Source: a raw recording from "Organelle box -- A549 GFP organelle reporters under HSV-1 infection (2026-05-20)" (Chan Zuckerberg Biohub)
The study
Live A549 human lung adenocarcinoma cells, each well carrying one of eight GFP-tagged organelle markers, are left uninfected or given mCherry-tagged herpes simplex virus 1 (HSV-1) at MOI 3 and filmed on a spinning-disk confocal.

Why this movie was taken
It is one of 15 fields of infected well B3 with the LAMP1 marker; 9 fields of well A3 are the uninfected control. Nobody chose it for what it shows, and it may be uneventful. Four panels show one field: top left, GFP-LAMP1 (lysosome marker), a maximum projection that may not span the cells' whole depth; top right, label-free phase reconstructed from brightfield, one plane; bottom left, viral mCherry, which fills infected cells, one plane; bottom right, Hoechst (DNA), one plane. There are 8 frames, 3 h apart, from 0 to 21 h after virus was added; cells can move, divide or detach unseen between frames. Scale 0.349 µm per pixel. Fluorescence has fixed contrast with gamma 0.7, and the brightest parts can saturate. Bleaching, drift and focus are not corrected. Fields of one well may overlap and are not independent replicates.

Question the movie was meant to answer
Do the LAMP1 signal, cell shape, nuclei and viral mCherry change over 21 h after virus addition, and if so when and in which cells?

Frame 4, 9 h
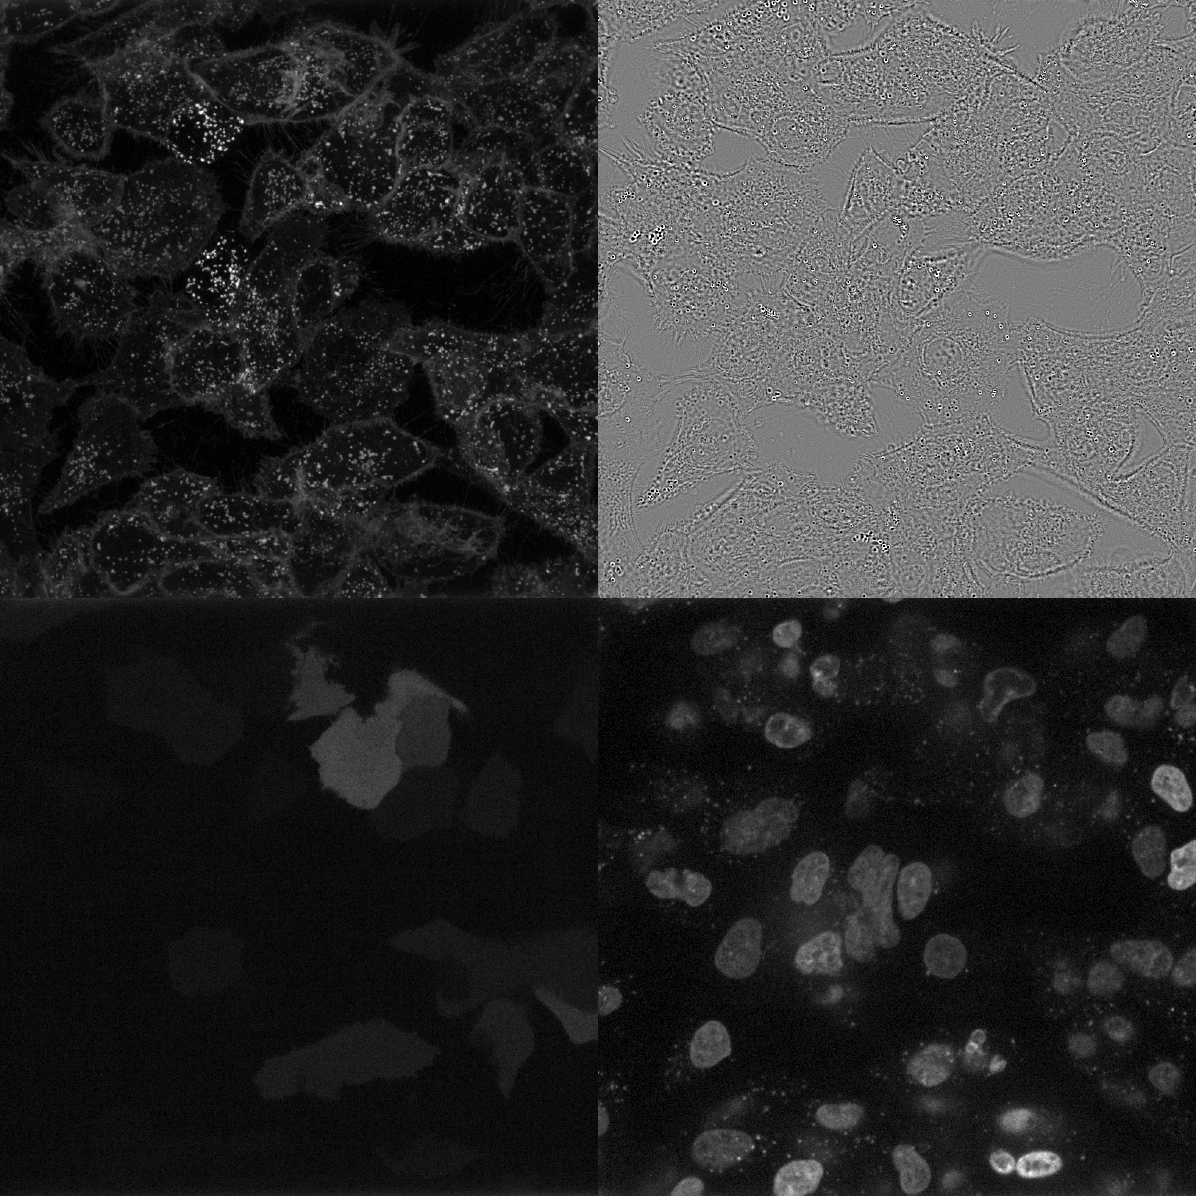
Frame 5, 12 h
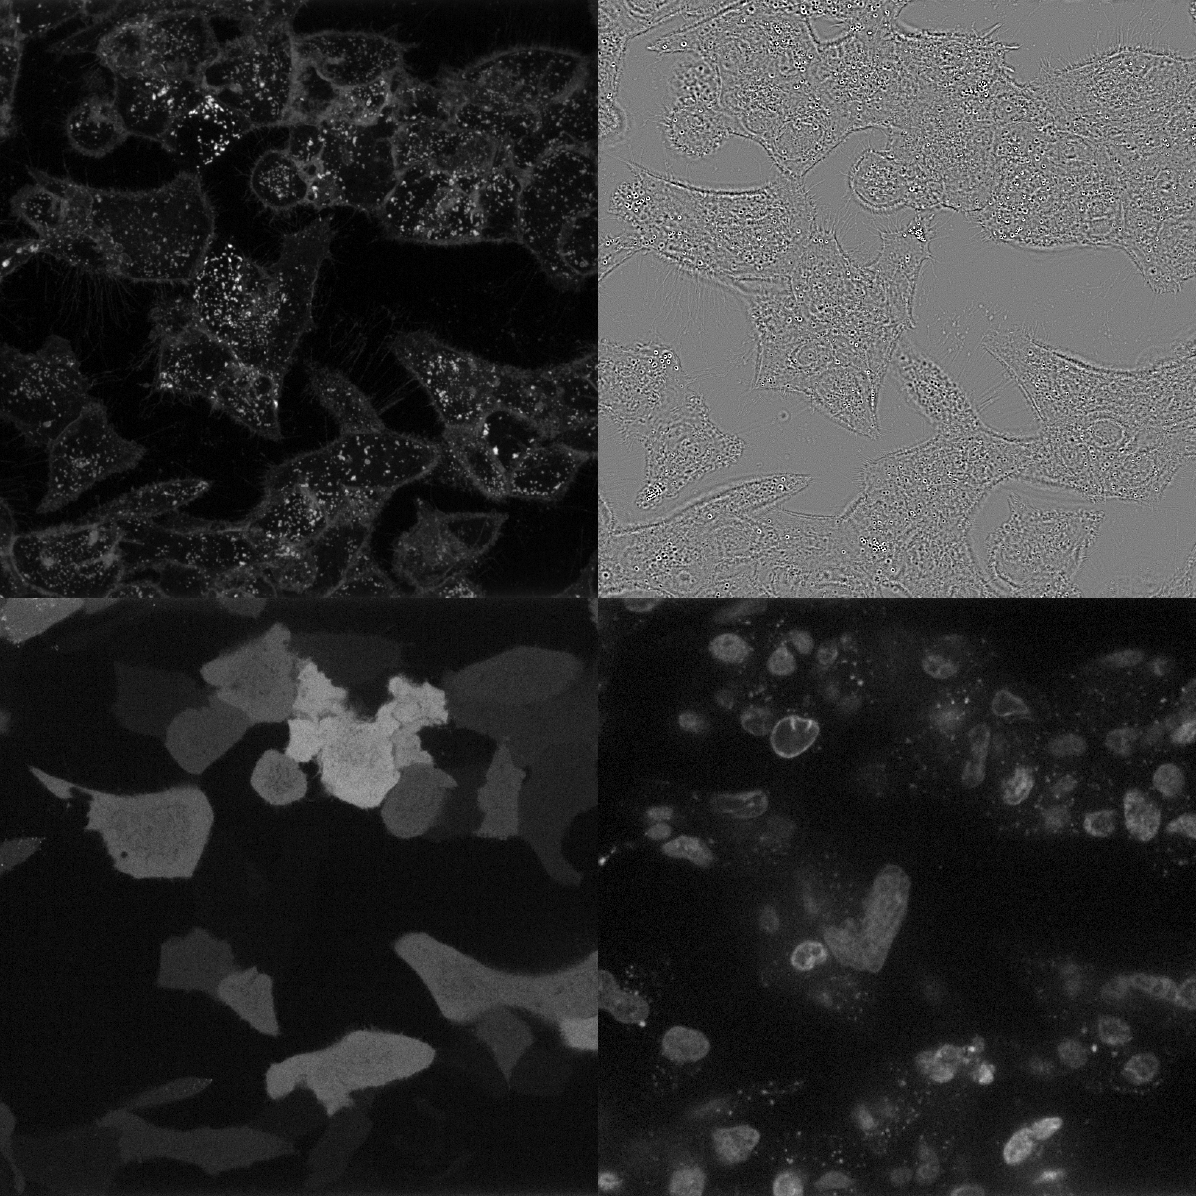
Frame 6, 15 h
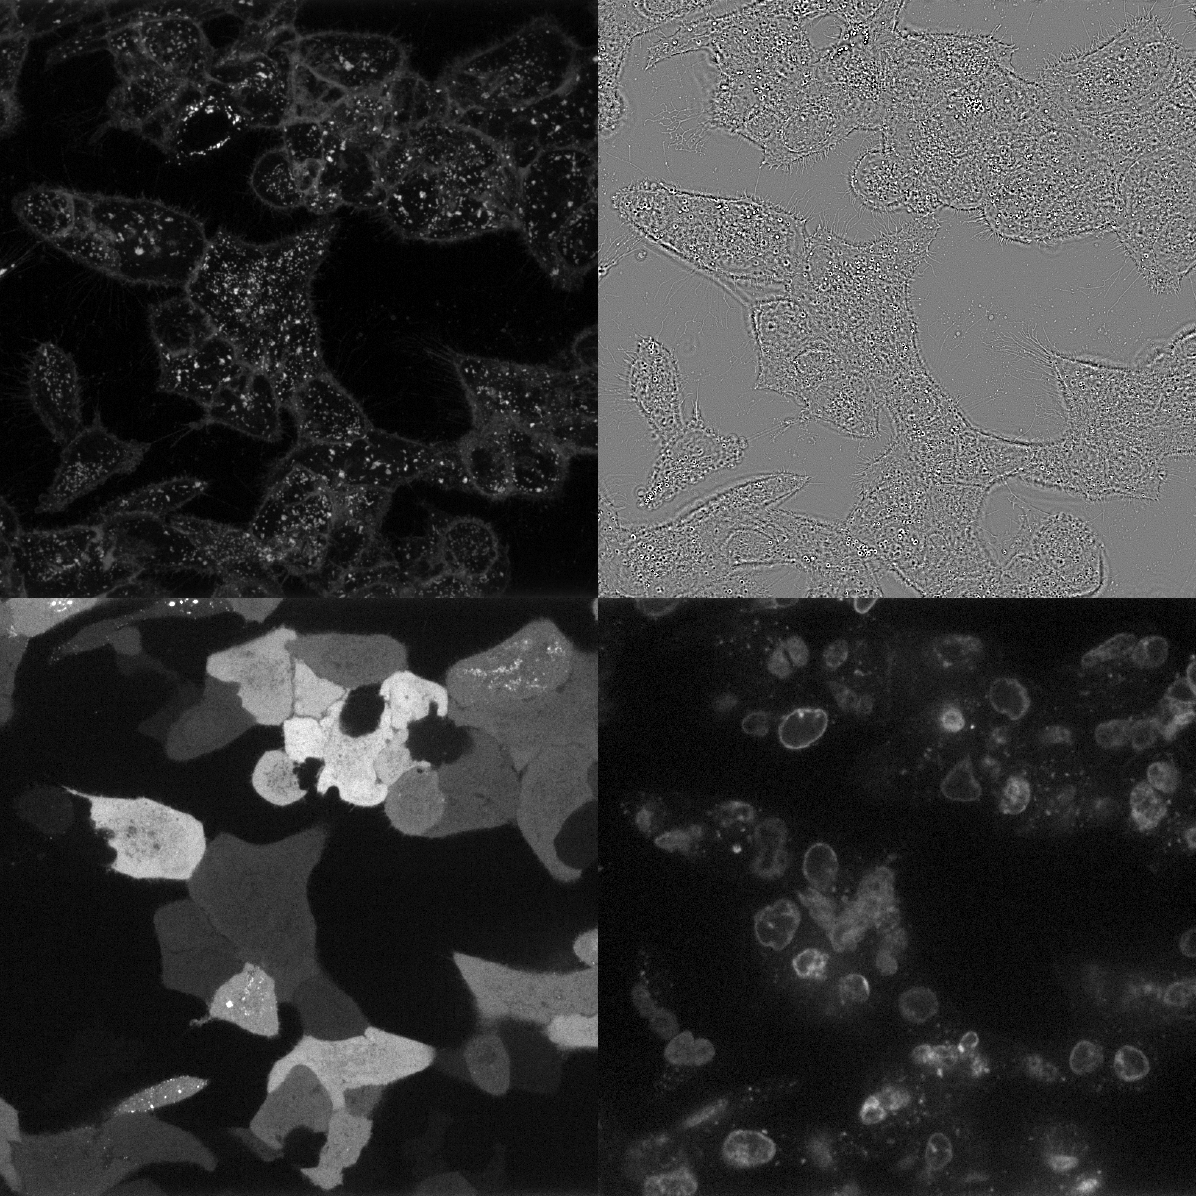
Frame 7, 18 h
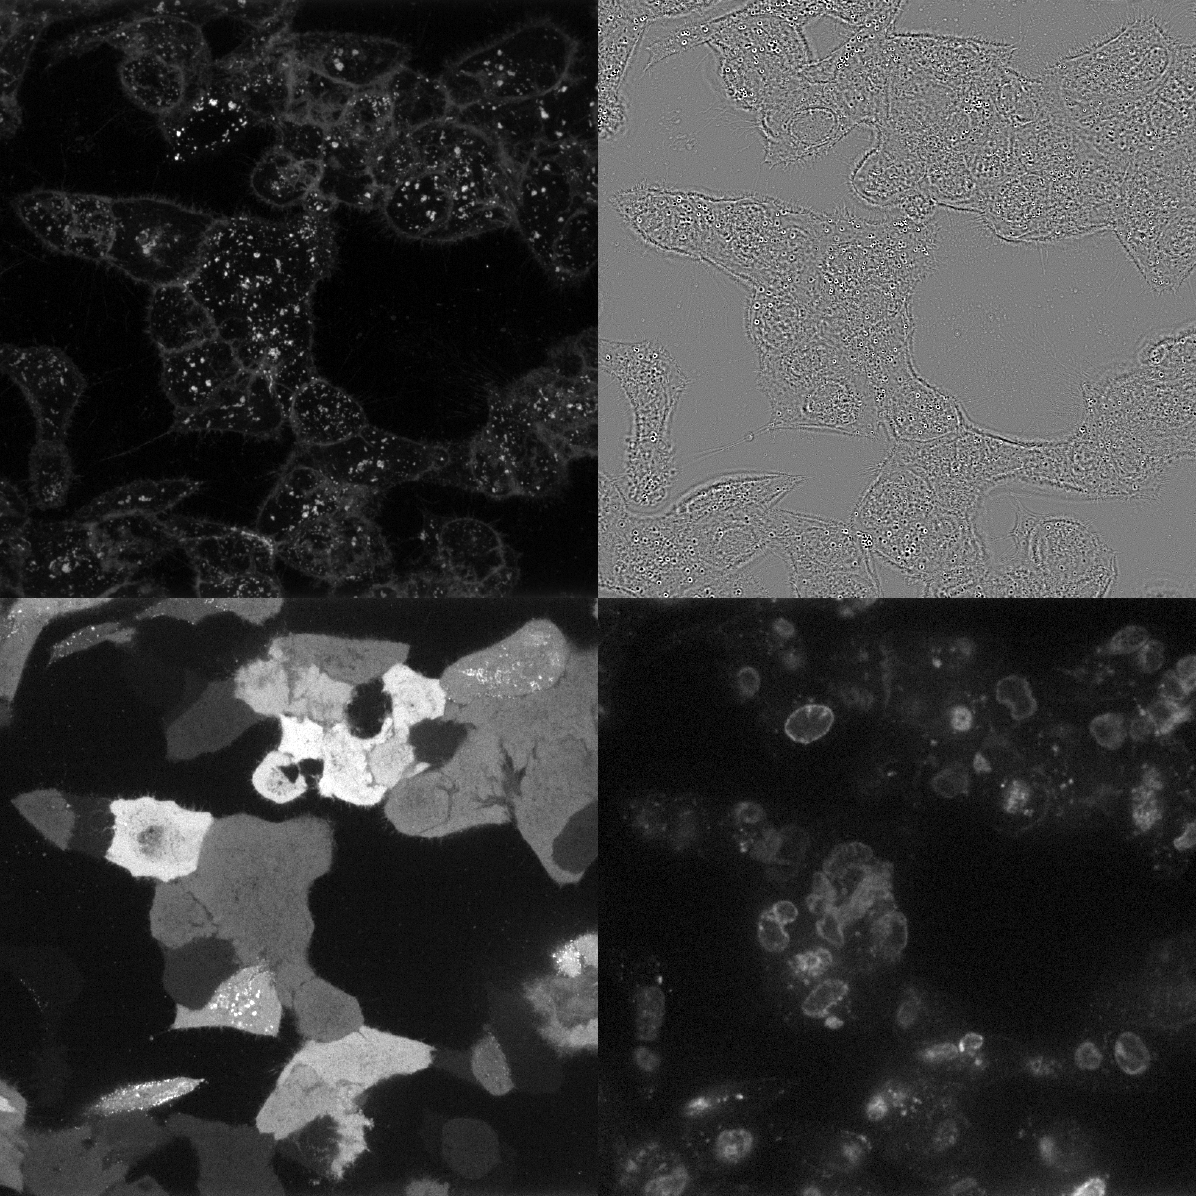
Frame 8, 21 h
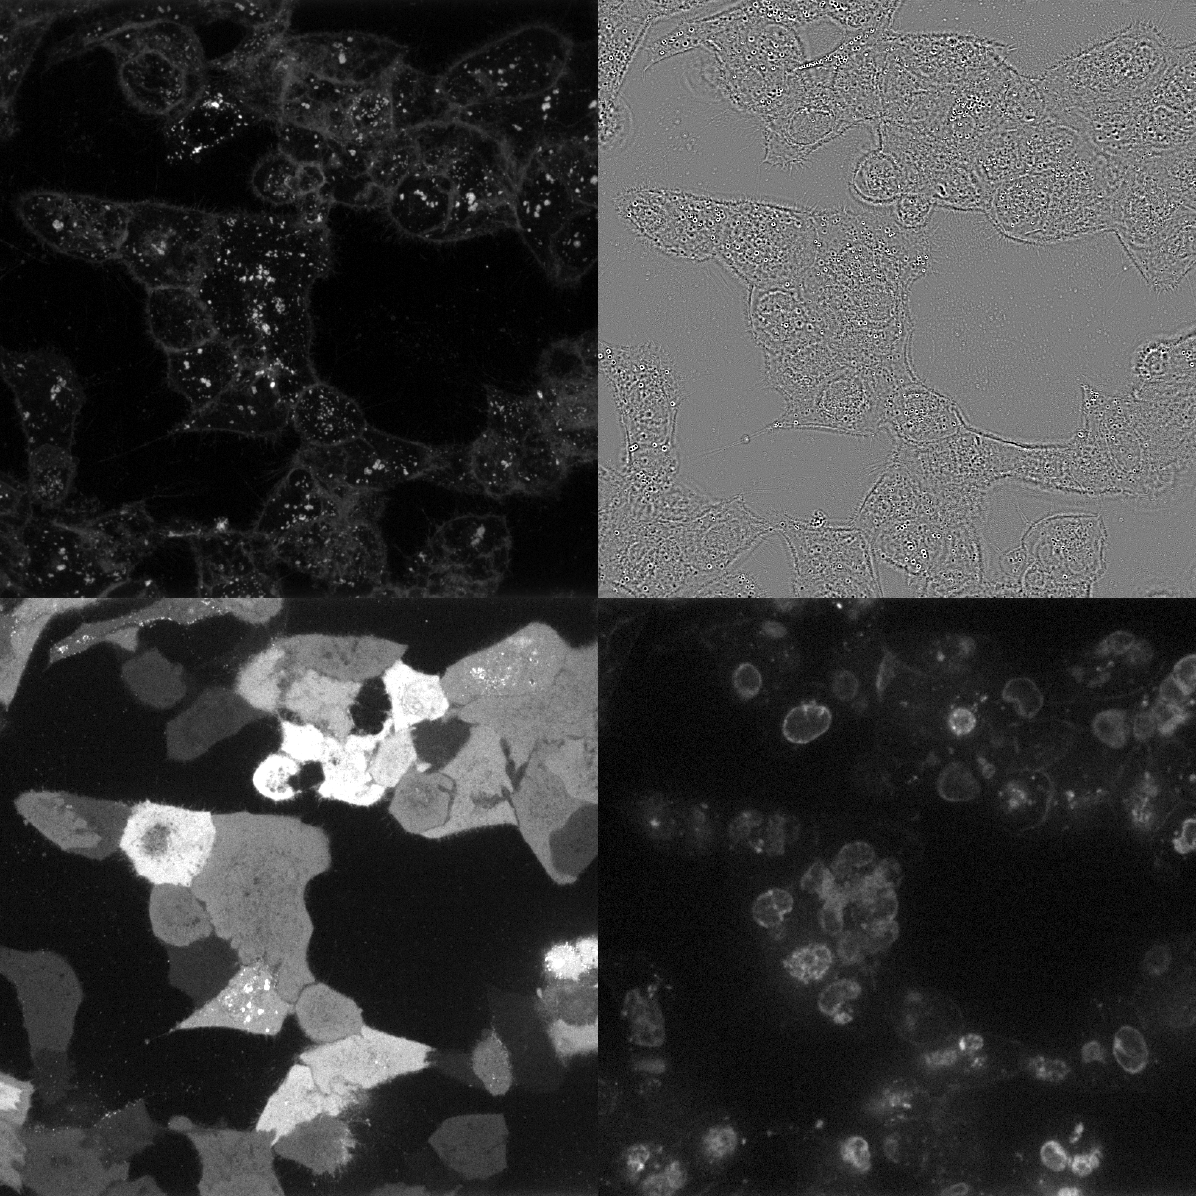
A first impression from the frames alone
Viral mCherry becomes punctate in only a few cells. Shown: bright mCherry puncta appear by 15 h in selected cells and become prominent in the triangular cell by 18-21 h, while equally bright or brighter touching cells remain diffuse. Expression level alone therefore does not explain them. Inference: they may be assembly sites, aggregates, autophagic or lysosomal mCherry (mCherry survives acid well), or taken-up infected-cell debris. They do not clearly match LAMP1, but the LAMP1 panel is a projection and mCherry is one plane.

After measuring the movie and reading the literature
Viral red signal turns grainy in few cells
In a minority of herpes-infected cells (roughly one in ten by an approximate automatic count) the virus's red marker gathers into small bright grains that mostly do not coincide with the lysosome marker, while some equally or more red cells stay smooth; the films cannot say what the grains are.

What cannot be tested comes first: these films lack any marker for virus particles, autophagy or aggregates, lack mCherry-only cells, and the record does not name the mCherry construct. The nature and cause of the grains are therefore open.

What is seen: the virus's red protein first fills cells, then gathers into grains in some of them. All three named cells do this: 11, 26 and 7 grains at 15 h against at most one negative noise event each. Two comparison cells stay smooth: one brighter than the triangular cell, and one about as bright as the oval cell at 18 h. Planted grains of similar contrast were recovered there in 44 of 53, 38 of 44 and 111 of 136 places. So the amount of diffuse red protein alone does not decide.

Several measurements narrow this. At 12 h grains are truly absent only in the triangular cell; the spindle may already have two and the oval test is insensitive to faint ones. At 21 h the triangular cell's count, 7 against 6, is no better than noise, though grains are plain by eye. Over four fields at 18 h, 15 of 164 automatic segments are grainy against 10 by the inverted control; the difference is clear below grey 130 (12 of 102 against 1), absent at 130-180 (3 against 3), and the brightest segments cannot be judged (0 of 31 against 6).

The grains recur in three of three further infected fields from the same well, and in none of two uninfected fields. This excludes autofluorescence, not virus-independent clumping. mCherry is a single plane, so projection cannot have made the grains, but one plane may hide grains in smooth cells.

Most grains are not at LAMP1 spots: 177 of 1,224 spot observations match against 11.1% expected, whereas 263 of 786 Hoechst-channel spots match. There is thus a small excess, and 'never lysosomal' would be too strong.

I lean towards aggregates or LAMP1-poor autophagic or endosomal vesicles (about 40%), because free mCherry is known to form autophagic puncta without virus (nearest opened paper, PMC13399571). Neighbour-derived material (25%) is suggested by 6 of 6 peaks in a dim zone of B_3_11, but no transfer was seen. Virus particles or assembly sites (25%) are suggested by rows on cell edges in B_3_8, like published HSV-1 egress clusters (PMC10002666), but require a structural fusion. More than one may be right. What remains new is small: a grainy-versus-smooth contrast for this reporter in A549 cells, of unknown cause.

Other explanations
1. Material taken from, or lying on or under the cell from, infected neighbours: about 25%. For: B_3_11 at 9 h, 6 of 6 peaks in a dim zone between two bright cells exceed nearby diffuse cytoplasm; the spindle cell leaves red debris; free specks reach 18 in 94k px at 21 h in B_3_11. Against: in B_3_14 at 9 h 0 of 11 peaks, and in the oval 0 of 36, exceed the brightest nearby cytoplasm (this neither needs nor excludes transfer); peaks brighter than donor cytosol are not simply diluted cytosol; only 2-4 free specks in the main field at 15-21 h; no transfer seen.
2. Virions, capsids or assembly sites, if mCherry is fused to a structural protein: about 25%. For: rows on edges and junctions in B_3_8 resemble published egress clusters; triangle spots overlie the nucleus 24/45 against 34% of area at 18 h. Against: 18/39 against 35% at 21 h is weaker, and the oval shows none (12/47 against 25%); mCherry fills cells; most segments are smooth.
3. mCherry in LAMP1-bright lysosomes: about 5% as the main cause; could explain the small excess match.
4. Optical or display artefact as the main cause: under 3%. Weak Hoechst association in B_3_11 and one B_3_8 region (r 0.13-0.18) is unexplained.
5. One-plane sampling may hide spots in smooth cells. This affects the cell-to-cell contrast, not the existence of spots, and cannot be excluded.

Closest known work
Nearest: PMC13399571 (opened, passages): untagged mCherry forms LC3-positive puncta in HeLa and HepG2 without virus. Same: mCherry puncta in cells with diffuse mCherry. Differs: no HSV, no smooth-versus-grainy cells; LC3 tested, which is untested here.
PMC10002666 (opened, passages): HSV-1 with tagged capsid and gM forms peripheral and junctional clusters, depending on cell type. Same: edge and junction dots. Differs: structural tags, not cell-filling mCherry in A549.
PMC11406995 (opened, passages): egress accumulations with Rab6a; same differences.
PMC7948757 (opened, passages): gC-mCherry moves from juxtanuclear domains to spread compartments and plasma membrane; infection stages coexist.
PMC3432071 (opened, passages): tagged VP26 aggregates in nuclei, depending on tag, cell type and stage.
PMC9241892 (opened, passages): mRFP capsids at cell edges in superinfection exclusion.
PMC3931630, PMC10085801 (abstracts): red tags freed from fusions or accumulating in lysosomes. PMC6570482, PMC10374626 (abstracts): HSV-1 outcome varies between cells.
Left as new: only the grainy-versus-smooth contrast for this reporter in A549 and its mostly LAMP1-negative character, cause unknown.

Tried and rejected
Autofluorescence: rejected, two uninfected fields essentially clean. Shot noise: rejected for the named cells except the 21 h triangle count; whole-field totals at 21 h are not usable (main: 73 peaks, 92 dips). Failure to see spots in smooth cells: rejected for lower-centre and for central at 18 h, not for the brightest cells. My first claim that all three cells lacked grains at 12 h: withdrawn for the spindle and weakened for the oval. Complete absence from LAMP1: withdrawn, small excess match. First spike test used slightly brighter spots; a check replaces it. A check returned nothing. Diluted neighbour cytosol as sole source: not supported in B_3_11, open in B_3_14. Projection, averaging or excerpting: mCherry is a single plane, so projection cannot create the red spots; downsizing blurs and cannot create them; gamma and saturation distort contrast, not presence. LAMP1 is a projection and channels may be taken at different moments, so the LAMP1 comparison is limited both ways.

